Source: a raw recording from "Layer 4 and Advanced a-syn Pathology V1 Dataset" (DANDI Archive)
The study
Alpha-synuclein preformed fibrils, which seed Lewy-like aggregates, were injected into mouse primary visual cortex (V1). Neuronal calcium was imaged there in vivo, in layer 4 at 3-6 months after injection and, in another mouse line, at a later stage of pathology.

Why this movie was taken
It is one of many runs collected to follow V1 activity after injection; nobody chose it for what it shows, and it may be uneventful. It is a spontaneous activity run in live Scnn1a-Cre:GCaMP8s mouse 1420, 3 months after injection; the file does not say whether this mouse got fibrils or was a control. Two-photon imaging of GCaMP8s, mainly in layer 4 excitatory neurons, which brightens when they fire; aggregates are not labelled. Left: fluorescence, fixed contrast. Right: same field, dF/F above each pixel's 30th percentile in this clip, 0% black to +74% white; fine speckle is noise, embossed edges are tissue motion. Imaged at 10 Hz, 4 raw frames averaged per movie frame (about 0.4 s), so faster events are blurred. The clip covers 59.6 s (raw frames 169-768 of 3000), rigidly aligned and smoothed; bleaching uncorrected. Depth and scale not given; the picture may be rotated or mirrored.

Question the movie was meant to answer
Which cells, if any, change in calcium signal during a spontaneous run, when, where, and how much is shared between cells?

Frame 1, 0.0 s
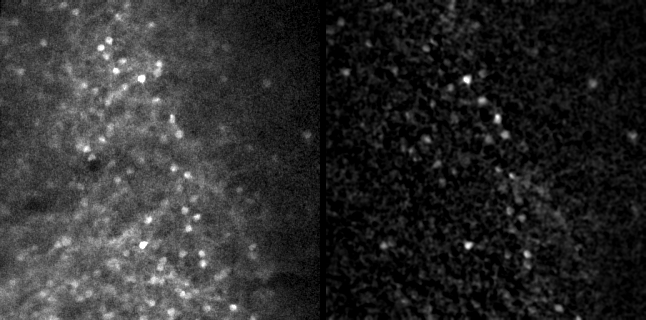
Layer 4 of V1 is the main cortical entry point for visual input from the thalamus, and its excitatory neurons relay that input to the layers above while exciting one another under tight local inhibition. Here Scnn1a-Cre restricts GCaMP8s largely to those neurons: somata stand out against a haze of labelled dendrites and axons, which thins toward one flank, probably because expression or the imaging plane leaves layer 4 there. The dark patches are probably blood vessels. Spikes open voltage-gated calcium channels, and the sensor reports the calcium that enters. With no imposed stimulus, firing should reflect recurrent drive, thalamic input and arousal. Fibril-seeded aggregates could alter this balance, but this mouse's treatment is unknown.

At the start, a minority of neurons hold calcium above their own baseline. The strongest are one soma in the upper part of the labelled territory and another isolated lower down, while a loose chain of cells along the flank is more moderately raised. Many somata that are bright in raw fluorescence are near baseline, so resting brightness does not mark current firing. The chain could be a co-active group, but faint neuropil beside it is also raised, so a focus shift or early bleaching could contribute. One frame cannot separate these.

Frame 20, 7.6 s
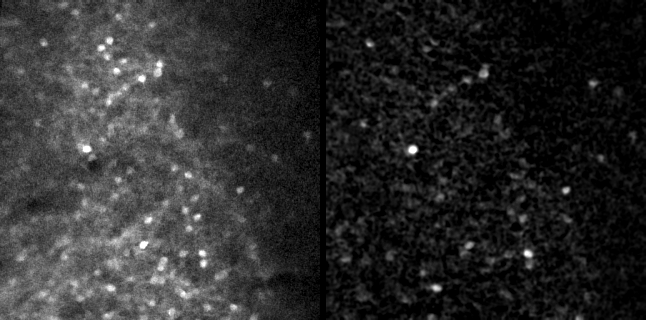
Layer 4 is firing sparsely, with different neurons taking turns rather than the network rising together. A soma beside the presumed vessel is only modestly raised at 4.0 s, saturates the dF/F scale by 5.2 s and is still high at 7.6 s. GCaMP8s usually decays within about a second after brief firing, so this cell probably kept spiking or fired repeated bursts. A close neighbour had brightened briefly near 2.4 s and is quiet while this one is high, so even adjacent cells are not locked together. A lower soma is strong only around 5.2 s, while another nearby stays raised from 4.0 s onward. Some overlap could reflect shared input, but their differing time courses argue against one common burst.

The flank chain fades over the first few seconds. Its upper somata also blur into a diffuse streak in raw fluorescence, which favours a focus shift over a co-active group ending, at least for those cells.

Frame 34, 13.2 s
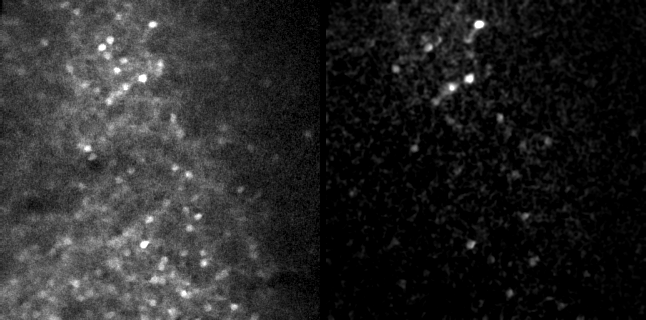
Activity passes to another set of neurons, so layer 4 is still sparse and staggered. The vessel-side soma stays saturated to about 10.4 s, fades by 12.4 s and is faint now. Its high signal lasted roughly six seconds, more than one brief burst would give, and its decline probably means firing slowed and calcium was cleared. Meanwhile a soma in the upper group rises at 8.4 s, peaks around 9.6-10.4 s and falls back by 12.4 s. A topmost soma switches on by 10.4 s and stays high. At 13.2 s two somata close to the one that had just faded brighten together, which could reflect shared input or direct coupling. A faint band joins this row, perhaps a labelled dendrite or out-of-focus cells.

The lower territory goes the other way: several somata raised at 8.4-10.4 s are mostly quiet by 12.4 s, and the surrounding haze dims too. A fall in local synaptic activity would explain that, but so would a small focus shift.

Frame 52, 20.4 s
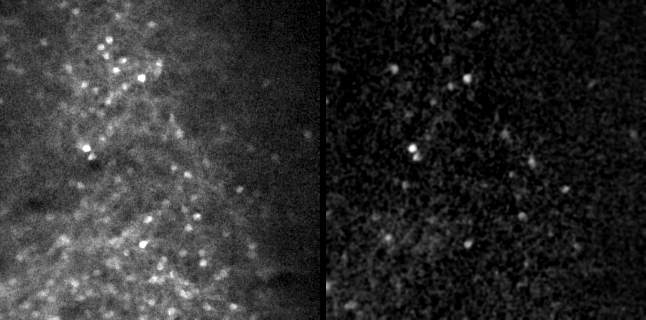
Layer 4 activity hands over locally again. Just above the vessel-side soma, a neighbour lights up by 15.6 s, holds through 16.8 s and dims by 18.0 s. The vessel-side soma begins rising as it fades, then saturates by 19.2 s together with the cell touching it, and both remain raised. This second strong episode shows that its earlier decline was a pause. The adjacent pair probably shares input, although signal spilling from the brighter soma could exaggerate the match.

The two upper cells that brightened together separate: one drops sharply by 14.4 s, while its partner stays high to about 15.6 s, weakens, then rises again by 19.2 s. Their coupling is therefore loose at most. The topmost soma weakens to about 20% above its baseline by 18.0 s but does not go dark, so some firing probably continues.

Around 19.2 s, the vessel pair, this upper cell, a lower soma and a flank soma overlap. Shared drive is possible, but most neurons stay quiet. The lower haze rises faintly by 20.4 s, either from neuropil activity or a focus shift.

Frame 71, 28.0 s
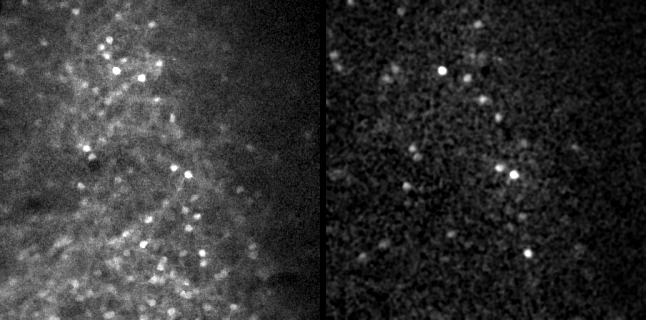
Layer 4 stays sparse, but two adjacent flank neurons now give the best case so far for shared drive. They are weak through 24.4 s, brighten together from 24.8 s to a peak at 25.2-25.6 s, fade together by 26.8 s and rise again from 27.2 s, one of them saturating by 28.0 s. Haze around them also rises at the first peak, as local dendrites and axons might if the input were common. Two cells higher along the same edge follow this dip and return more weakly, so the group may be wider.

Earlier, a soma high on the flank and a distant one beyond the flank edge jump together within one frame at 21.2 s, just after a brief lift across the field at 20.8 s, then decay unequally. That suggests a shared trigger, but the lift could have helped both.

Other neurons keep their own timing. An upper soma starts by 23.6 s and stays saturated from 25.2 s, probably by sustained or repeated firing. A fine process beside it brightens early and may be its dendrite. A lower soma switches on at 26.4 s and persists. The vessel pair weakens, but its two cells fade unequally, so spillover alone cannot explain them.

At 28.0 s, the flank streak resolves into a compact soma, suggesting a focus shift that could exaggerate some rises there.

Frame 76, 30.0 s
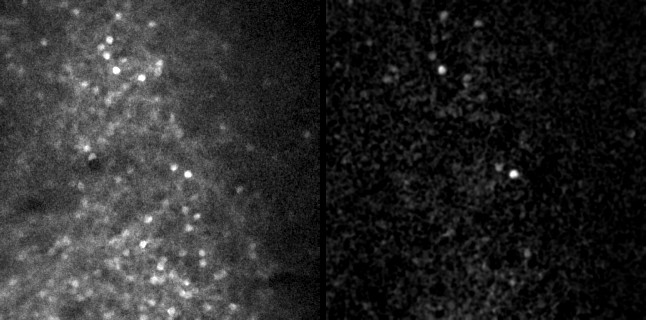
Layer 4 activity narrows to a few neurons, and the flank pair that looked like the best case for shared drive comes apart. One cell stays at or near saturation through 30.0 s, while its neighbour weakens by 28.4-28.8 s and is faint by the end. Both remain compact in raw fluorescence, so defocus alone is unlikely to explain the split. They may have shared the onset of their input, but one probably kept firing through its own excitability or additional input.

The lower soma declines gradually over two seconds, slower than GCaMP8s usually decays after brief firing, so its spiking probably tapered off. A soma just above it is up from 28.4 to 29.2 s, then nearly gone. The vessel pair fades, while the upper soma still holds a weakening signal.

Haze lifts across much of the territory at 29.2 s and is gone by 29.6 s, either a brief neuropil event or motion. The upper flank soma blurs into a streak again, so a focus shift probably exaggerates some losses there.

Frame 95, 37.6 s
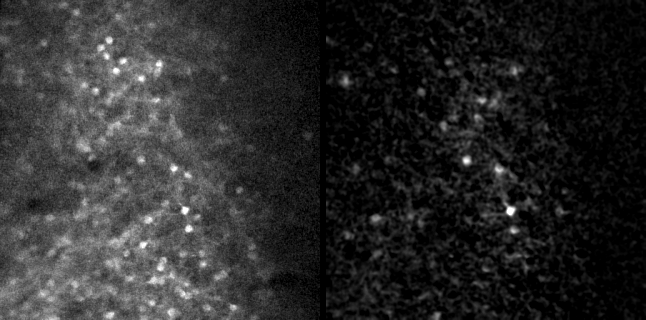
Layer 4 falls nearly quiet, then recruits a new local cluster at the flank. From 30.4 s many active cells and the field as a whole dim together within about a second. The vessel-side soma turns from a compact cell into a diffuse patch in raw fluorescence, so a focus shift explains at least its loss and probably exaggerates the lull. Real firing survives it: the upper soma drops to about a third above baseline and fades by 32.4 s, while the flank soma recovers at 31.6 s before falling to baseline, as after a last burst.

Single cells and small groups take over. At 33.6-34.0 s an upper soma and two neighbouring lower somata rise almost together. The lower two stay high to 35.2 s and are faint by 36.4 s, a match consistent with shared input.

By 37.6 s a soma below the earlier flank pair saturates, while the cell beneath it, already rising at 36.8-37.2 s, and another above are raised too. Only the pair member that faded first is clearly active again, supporting the view that these two neurons fire separately. A fine strand between it and the saturated soma may be a labelled dendrite, but does not prove a connection.

Near-simultaneous onset suggests common drive. However, fine tissue texture away from the active cells also changes around 36-38 s, so the imaging plane probably moved and exaggerates the cluster.

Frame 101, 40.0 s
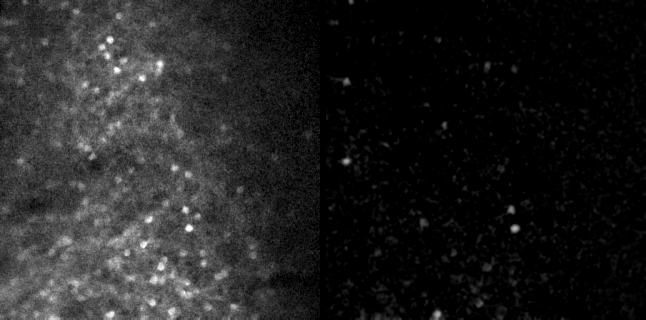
The flank cluster breaks up in sequence, so its neurons may have shared an onset but not one common burst. The upper cell of the two stacked flank neurons stays saturated to 38.8 s, then declines. The cell beneath it, only moderately raised before, also reaches saturation at 38.8 s and is the stronger by 39.6 s. Delayed or stronger input could explain the lag, and one neuron driving the other is possible but untested. Fine strands leaving the first soma fade as it weakens, which suggests they are its dendrites, carrying calcium from its own spikes or synaptic input.

Elsewhere, an upper soma peaks around 38.0-38.4 s and then decays, while one at the far side of the field rises by 39.2 s and persists. A soma above the stacked neurons fades from dF/F and raw fluorescence, as a vessel-side cell sharpens, so focus probably contributes.

At 40.0 s the haze drops by roughly 5% in one frame, over the sparsely labelled flank as well, without an obvious loss of sharpness. A shared fall in dendritic and axonal calcium would do this, but so would an optical change, so the final dimming cannot be read as network silencing.

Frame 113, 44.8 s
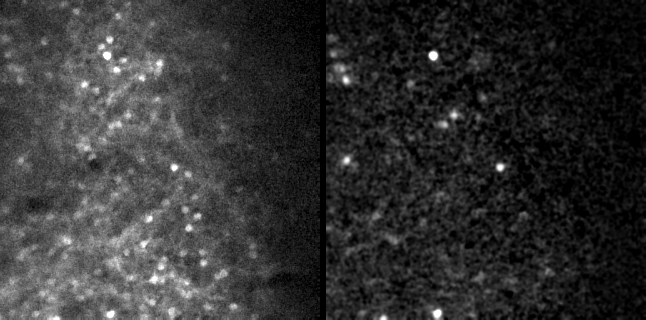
Layer 4 moves from a lull to a new sparse set of active neurons, recruited one after another over about three seconds. The stacked flank neurons keep fading, and almost nothing is strong at 41.6 s. An upper soma appears at 41.2 s, holds at about a third above baseline, then climbs from 42.8 s to saturation by 44.0 s and holds. Such a slow, stepped climb suggests spikes accumulating rather than one brief burst. A small far-side group builds from 42.4 s. One member of the earlier flank pair, the one that faded first, starts near 43.2 s and saturates by 44.4 s. Its partner stays about equally bright in raw fluorescence and does not join, so these two neurons clearly can fire apart.

Two adjacent somata between the upper group and the vessel are both raised at 43.2 s. One stays high through 44.8 s while the other dips at 43.6-44.0 s and recovers, suggesting partly shared input at most.

At 44.8 s weak signal lifts everywhere, by roughly a tenth and in proportion to the labelling already there. Diffuse dendritic and axonal calcium shared across the field could produce this, as neuropil signals in layer 2/3 of mouse V1 are coherent over at least 200 µm (PMC5519560). An optical change could too. Either way, few somata saturate with it.

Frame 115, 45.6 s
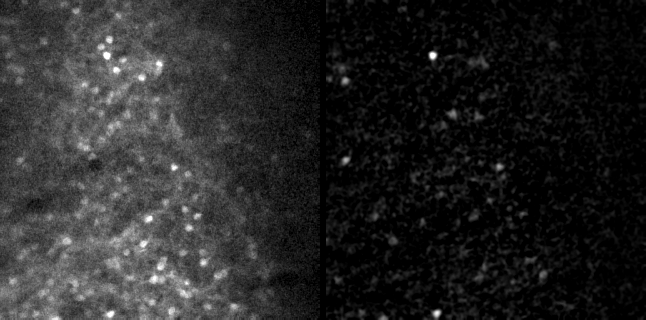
Layer 4 is coming down from this latest round of firing, but its neurons do so at different rates. The flank-pair member, saturated at 44.4 s, is already lower at 44.8-45.2 s and back near baseline at 45.6 s, at about 18%. A fall that fast suggests its firing stopped, with the sensor following. The upper soma that climbed slowly stays near saturation, and one at the lower edge is still high, so both probably kept spiking while others stopped. The two adjacent somata between the upper group and the vessel now fade together, which keeps partly shared input possible after their earlier mismatch.

The lift at 44.8 s reverses by 45.6 s across the field, the sparsely labelled flank included. It lasted under a second, which fits either a brief shared rise in dendritic and axonal calcium or an optical change; this movie has no second, calcium-insensitive label to separate them. Some somata, including the flank cell's partner, also dim in raw fluorescence, so this common fall exaggerates some losses. No new neuron switches on strongly.

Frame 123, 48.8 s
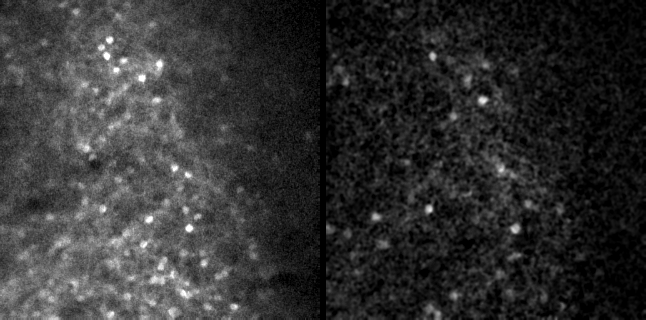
Layer 4 falls almost quiet, then starts another sparse round with different neurons. Most of the last set is near baseline by 46.8-47.6 s. The upper soma that climbed slowly also comes down slowly, over about two seconds, and never quite goes dark, so its firing probably tapered off. The lower-edge soma is similarly slow and gone by 48.4 s.

Two distant neurons lead the new round: a soma in the upper group and one among the lower flank cells are both up at 48.4 s. The upper one weakens by 48.8 s, as after a short burst, while the flank cell strengthens, so any shared drive did not hold them together. Two further somata, one just below the upper group and one mid-territory, appear only at 48.8 s.

Those latecomers also emerge newly in raw fluorescence as some lower somata blur and signal lifts across the field, even over the sparsely labelled flank. A focus shift probably exaggerates this apparent recruitment, though the 48.4 s onsets precede the strongest lift and are more likely firing.

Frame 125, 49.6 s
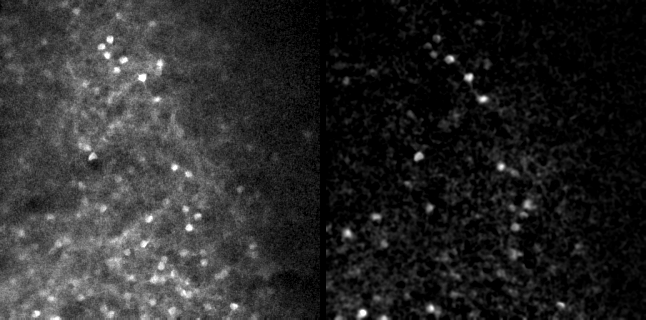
Layer 4 recruits another sparse set in steps, and three neurons in a row along the upper group end up active together. The lowest, already raised at 48.8 s, saturates at 49.2 s. The two above it rise strongly only by 49.6 s, within one movie frame, and one of them had shown a weaker rise at 48.4 s. Shared input to those two, or recurrent excitation from the first, would fit, but the order proves neither. A fine strand between the lower two may be a dendrite and does not show a connection.

One cell of the flank pair saturates at 49.2 s, then eases, while its neighbour rises only weakly, so their drive is shared in part at most. This is the same member that fired alone at 44.4 s. The mid-territory soma fades.

The field-wide lift recedes as these cells strengthen, so firing explains the upper latecomer of 48.8 s better than focus does. The cell touching the vessel-side soma also brightens sharply at 49.6 s. It was already visible as a dim cell beside the presumed vessel, so a brief burst is plausible. A bottom-edge soma newly appears from 49.2 s, where a small focus shift could contribute.

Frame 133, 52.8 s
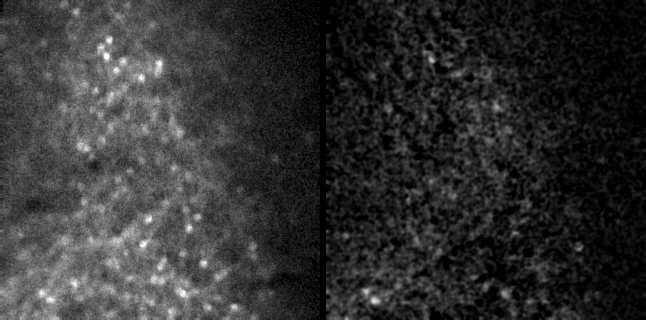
Layer 4 hands over once more, then quiets before tissue movement obscures it. The three upper-row neurons weaken within 0.4 s and are faint by 50.8 s, fitting a short shared burst. Two other upper somata and one in the lower territory are raised by 50.8 s. One upper soma and the lower one peak sharply and fall by more than half over the next 1.2 s or so, while the other upper soma declines more gradually, so its firing probably tapered off. Their overlap across distant sites could reflect common drive, such as a brief arousal change, but most neurons do not join. Haze around the active lower soma rises at 50.8 s while the sparsely labelled flank stays dark, which favours local dendritic and axonal activity over focus.

By 51.6 s few neurons remain active. The widespread lift at 52.4-52.8 s is probably not simple network activation: fine detail blurs by about a fifth at 52.8 s, many somata soften, and the tissue texture changes at the same moment, so the imaging plane probably moved. A lower soma pair newly emerges with it. A neuropil rise under the blur cannot be excluded. The cell touching the vessel-side soma dims back to its usual level by 50.8 s, as expected when a burst ends.

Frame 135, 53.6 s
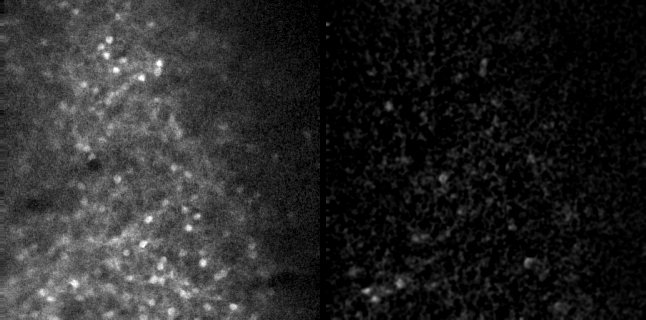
Layer 4 is mostly quiet, and the widespread lift is better explained by tissue movement than by a network burst. It lasts through 53.2 s, then collapses by 53.6 s, even over the sparsely labelled flank, while many somata sharpen in raw fluorescence. The blur has therefore largely passed. The fine tissue texture does not return to what it was just before the lift, however, so the neurons are probably now viewed at a slightly different depth. Comparing who is active before and after this moment is unsafe.

The lower soma pair outlasts the lift: both cells stay raised through 53.2 s and remain visible, though weaker, at 53.6 s. Firing is therefore plausible for them, although the new plane may have revealed them and refocusing may exaggerate their decline. A neighbour joins them at 53.6 s, possibly through shared local input, and a soma lower on the flank also rises modestly. An upper far-side soma is clearest at 53.2 s and persists more weakly, so its signal does not simply follow the lift.

A mid-territory soma appears at 53.6 s as a faint ring, probably cytoplasmic sensor around a dark nucleus. It also newly sharpens in raw fluorescence, so this may be refocusing rather than firing.

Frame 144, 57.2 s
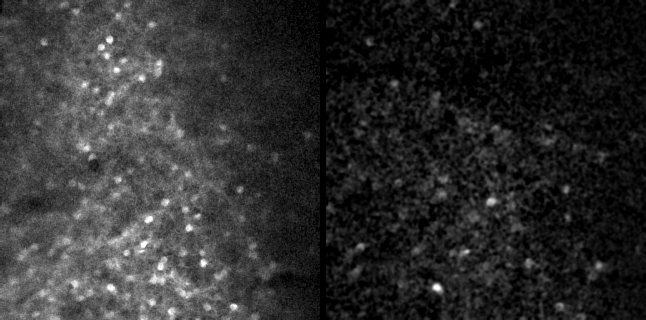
Layer 4 falls close to silent by 55.2 s, after another haze lift at 54.0-54.4 s whose embossed edges point to tissue movement, and then activity restarts in a few scattered neurons. The lower pair and the neighbour that joined it fade together by 54.8-55.2 s, which suggests their shared episode simply ended. The next strong cell, a different lower soma, idles at about a quarter above baseline from 54.0 to 55.6 s, jumps to saturation at 56.0 s within one frame and is still high at 57.2 s. It brightens in raw fluorescence while nearby cells stay similar, so a burst followed by sustained or repeated firing fits best. A lower flank soma is also up by 56.0 s and persists, but at this distance shared drive is only a guess.

An upper soma peaks at 56.0 s and then weakens. Haze rises around it while the sparsely labelled flank stays dark, so local neuropil activity is plausible.

A mid-territory soma strengthens sharply by 57.2 s. Haze lifts across much of the field then, and several somata newly emerge in raw fluorescence, so a focus shift could exaggerate this late recruitment.

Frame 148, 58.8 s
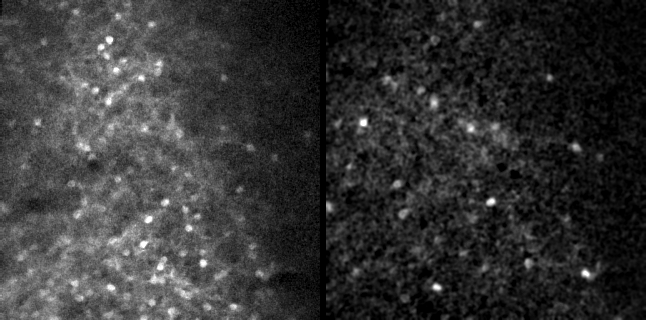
Layer 4 starts another sparse round while two neurons from the last one keep going. The mid-territory soma stays high even at 58.0 s, when the earlier haze lift has partly receded, so sustained or repeated firing explains it best. The lower soma, up since 56.0 s, hardly weakens by 58.8 s, so it too probably kept spiking.

The strongest newcomer, a soma on the side away from the sparsely labelled flank, is rising at 58.0 s and saturated by 58.4 s. A short process beside it brightens then, perhaps its dendrite. Two other somata, one upper and one nearer mid-field, also rise at 58.4 s and remain up, so brief shared drive is possible, though most neurons do not join.

A lower flank soma saturates by 58.8 s, while its close neighbour, active since 56.0 s, has been fading gradually. Haze rises broadly at 58.4-58.8 s and adds to every cell, but it reaches only a few per cent, far less than these somata. Fine tissue texture shows no unusual change at these onsets, so firing fits the newcomers better than a focus shift does.

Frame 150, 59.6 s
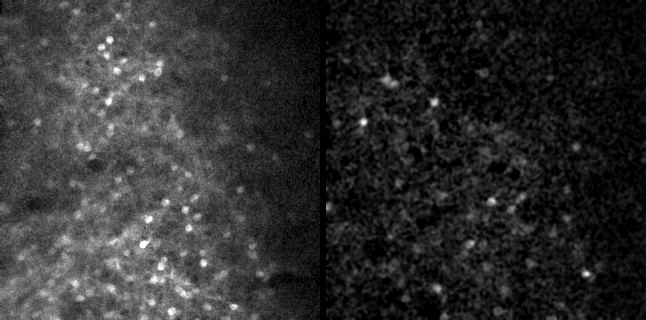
Layer 4 ends the clip as it has run throughout, with a few neurons still firing while others drop out on their own schedules. The strongest newcomer, on the side away from the sparsely labelled flank, stays high as the haze partly recedes by 59.6 s, so real firing explains it best. Two upper sites also persist, while the lower soma active since 56.0 s falls by about a third at 59.2 s, as if its spiking slowed or stopped. The mid-territory soma drops as fast, then partly recovers, perhaps with renewed spikes. A lower soma that is steadily bright in raw fluorescence rises modestly. Several other losses coincide with blurring, so focus probably exaggerates them.

Over this minute, neurons overlap in small, changing groups, sometimes sharing an onset but rarely a full time course. At most 18 of 156 sites that changed are clearly raised at once, near 58.8 s, modestly more than independently shifted traces give. About 3% of pairs correlate strongly, against 0.4% by chance. That suggests weakly shared drive on individual firing, with no clear network-wide burst, although common tissue movement could produce some of the sharing. The imaging plane probably also changed during the clip, so some changes of cast are changes of view. Without treatment status or a comparison animal, none of it can be tied to fibrils.

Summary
Layer 4 excitatory neurons receive thalamic input and excite one another under tight inhibition. Spikes admit calcium, which GCaMP8s reports. In this minute, activity stays sparse and passes between small, changing groups. A soma beside the presumed vessel brightens from about 4.0 s, stays saturated to 10.4 s, fades, then returns by 19.2 s with an adjacent cell. Two flank neighbours rise together from 24.8 and again from 27.2 s, but one soon weakens while the other stays high to about 30 s and rebounds at 31.6 s. After a lull near 32.4 s, a flank cluster forms at 37.6 s and breaks up in sequence by 40.0 s. New sparse sets follow at 42-45, 48-51 and 56-59.6 s, separated by near-quiet periods. The tissue probably also moves through the focal plane: fine texture away from active cells changes between about 30 and 38 s and again at 52.4 s, so part of the turnover is a change of view. Field-wide lifts last about a second or less. Only that at 52.4-53.2 s comes with marked blur and is probably movement; the others could be shared dendritic and axonal calcium or optical.

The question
The movie answers this partly. Individual neurons clearly change: the upper soma at 28.0 s and the upper and flank somata at 44.4 s saturate while most cells stay near baseline. The vessel-side soma fires strongly early on, but its loss after about 31 s is at least partly focus, since it blurs. Sharing is limited. The best cases are the flank pair at 24.8-28.0 s, two neighbouring lower somata at 33.6-36.4 s and three upper-row cells at 49.6 s. Others share an onset but diverge, and one flank-pair member fires alone at 44.4 s. At most 18 of 156 changing sites are raised together; about 3% of pairs correlate strongly, against 0.4% by chance, and common movement may explain some of that. No somatic network-wide burst is evident. Plane changes, 0.4 s averaging and display saturation prevent measuring exact amplitude, order or correlation. Treatment effects cannot be judged.

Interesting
Some neurons stay high for several seconds, such as the vessel-side soma (about 5-11 s) and the upper soma (about 24-30 s). This could mean repeated bursts or slow calcium clearance. I am fairly confident that signals are prolonged, but not of the cause. Cell-attached recording during imaging would separate them.

Neighbours sometimes start together and then part, as the flank pair does by 28.8 s. They may share input but differ in excitability or inhibition. Confidence is moderate, from few events. Onset and duration correlations across all 3000 raw frames, corrected for axial motion and neuropil, could be compared with shuffled data, then paired recordings could test coupling.

Some somata are persistently bright yet rarely rise above baseline; one of the brightest upper somata never exceeds about 22%. They may express more sensor, hold high resting calcium, or fire so steadily that the baseline hides it. Confidence in the cause is low. A co-expressed reference fluorophore, lifetime calcium imaging and cell-attached recording would help. The same reference would also show whether the field-wide lifts are calcium.

